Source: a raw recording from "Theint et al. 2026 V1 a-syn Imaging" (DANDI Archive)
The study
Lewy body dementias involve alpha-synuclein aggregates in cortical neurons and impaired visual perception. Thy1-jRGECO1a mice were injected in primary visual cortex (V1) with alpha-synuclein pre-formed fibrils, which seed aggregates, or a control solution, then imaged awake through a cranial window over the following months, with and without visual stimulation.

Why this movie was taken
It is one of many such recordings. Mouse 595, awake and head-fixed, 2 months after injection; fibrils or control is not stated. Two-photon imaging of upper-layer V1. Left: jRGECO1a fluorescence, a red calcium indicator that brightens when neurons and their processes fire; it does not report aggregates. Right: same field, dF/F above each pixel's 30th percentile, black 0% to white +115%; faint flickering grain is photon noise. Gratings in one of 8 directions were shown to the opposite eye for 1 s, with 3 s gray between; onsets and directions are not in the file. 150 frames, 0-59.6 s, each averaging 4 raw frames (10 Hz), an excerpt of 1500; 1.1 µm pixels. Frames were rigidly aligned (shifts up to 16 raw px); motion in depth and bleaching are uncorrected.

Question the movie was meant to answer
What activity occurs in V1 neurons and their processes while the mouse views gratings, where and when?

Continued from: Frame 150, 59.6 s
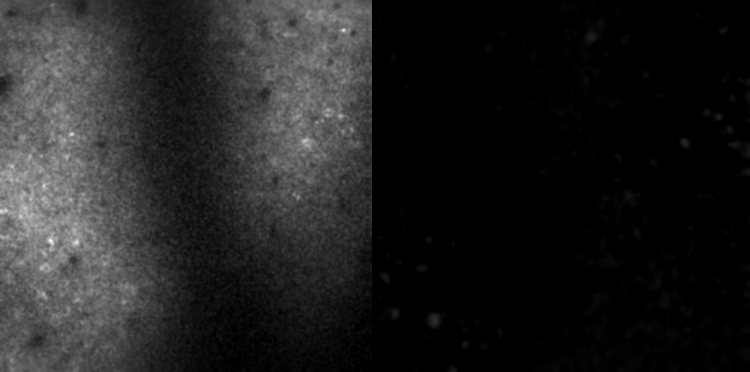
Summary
Upper-layer V1 neurons combine thalamic and layer 4 drive with recurrent and behavioural-state input. Their spikes admit calcium, which jRGECO1a reports as transients lasting longer than the spikes. Here, sparse firing by changing sets of somata alternated with brief, broad neuropil rises of roughly 10-30%, near 0.4, 4.0, 8.0, 12.0-12.4, 20.4, 24.8, 28.4, 32.0, 36.0, 40.0, 44.0 and 52.4 s. The rises usually fell within about a second and recruited partly different cells each time, as expected if shared input reaches neurons with differing preferences. A few cells recurred on the beat. An off-beat event at 17.6-18.0 s recruited many somata, and smaller off-beat rises came at 41.6 and 42.8 s, so recurrent activity or arousal probably also drives the network. Quiet intervals, such as 49.6-51.6 and 58.8-59.2 s, separated responses.

The mouse probably moved from about 9 s, with the brain sliding back until about 13 s, and again at 44-49 and 54-58 s, with displacement from 47.2 and 55.6 s. The strips and discs that appeared during displacement were tissue shifted over a mismatched baseline. By 59.6 s only a weak, scattered rise had begun.

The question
The movie answers partly. Where: activity appears in scattered somata and diffuse neuropil on both sides of the vessel shadow, often stronger on the more brightly labelled side; individual dendrites and axons were not securely resolved. When: 4.0 s is the strongest rhythm in the neuropil, and activity is highest in the first second of each 4-s cycle. A grating recording from the same mouse a month earlier shows the same rhythm, and a black-screen recording a month later does not, which makes visual drive likely. The beat near 16 s was very weak, that near 48 s is insecure, and that near 56 s is likely but mixed with movement. Without onsets and directions, exact latency and tuning cannot be shown. Focus changes confound some cell turnover. The movie says nothing about fibril effects.

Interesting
1. Neuropil and somata seem partly uncoupled: neuropil rose about equally at 17.6 and 20.4 s, yet about twelve somata stood out at 18.0 s and three at 20.4 s. Input may often stay below spike threshold, or inhibition may limit output. In other work, layer 2/3 neuropil answers gratings more reliably than neighbouring cells (PMC5519560). Confidence is moderate to low, because depth shifts could hide somata. Multi-plane imaging with separate axonal and somatic indicators would test it.

2. One compact patch near the lower margin, probably one or two neurons, was clearly active only within about 1.2 s after a 4-s beat, most clearly near 4, 8, 20, 24, 36 and 40 s, and never at other times while the tissue was in place. A neuron beside the hole across the shadow was less strict, bright on beats near 4, 24, 28, 36, 40 and 44 s but also at 30.0 and 41.6 s. Skipped beats could reflect direction preference or trial variability. Confidence is moderate for timing and low for tuning. Stimulus logs and repeated directions would test it.

3. The broad rise at 8.0 s preceded displacement at 9.2 s, and the one at 44.0 s began as the image started to streak. Arousal may raise V1 activity around movement onset, and locomotion is known to enlarge excitatory responses during gratings (PMC5030095), though most rises had no such sequel and chance is plausible. Confidence is low. Pupil and running records, stimulus times and a calcium-insensitive reference fluorophore would separate arousal, grating drive and motion.

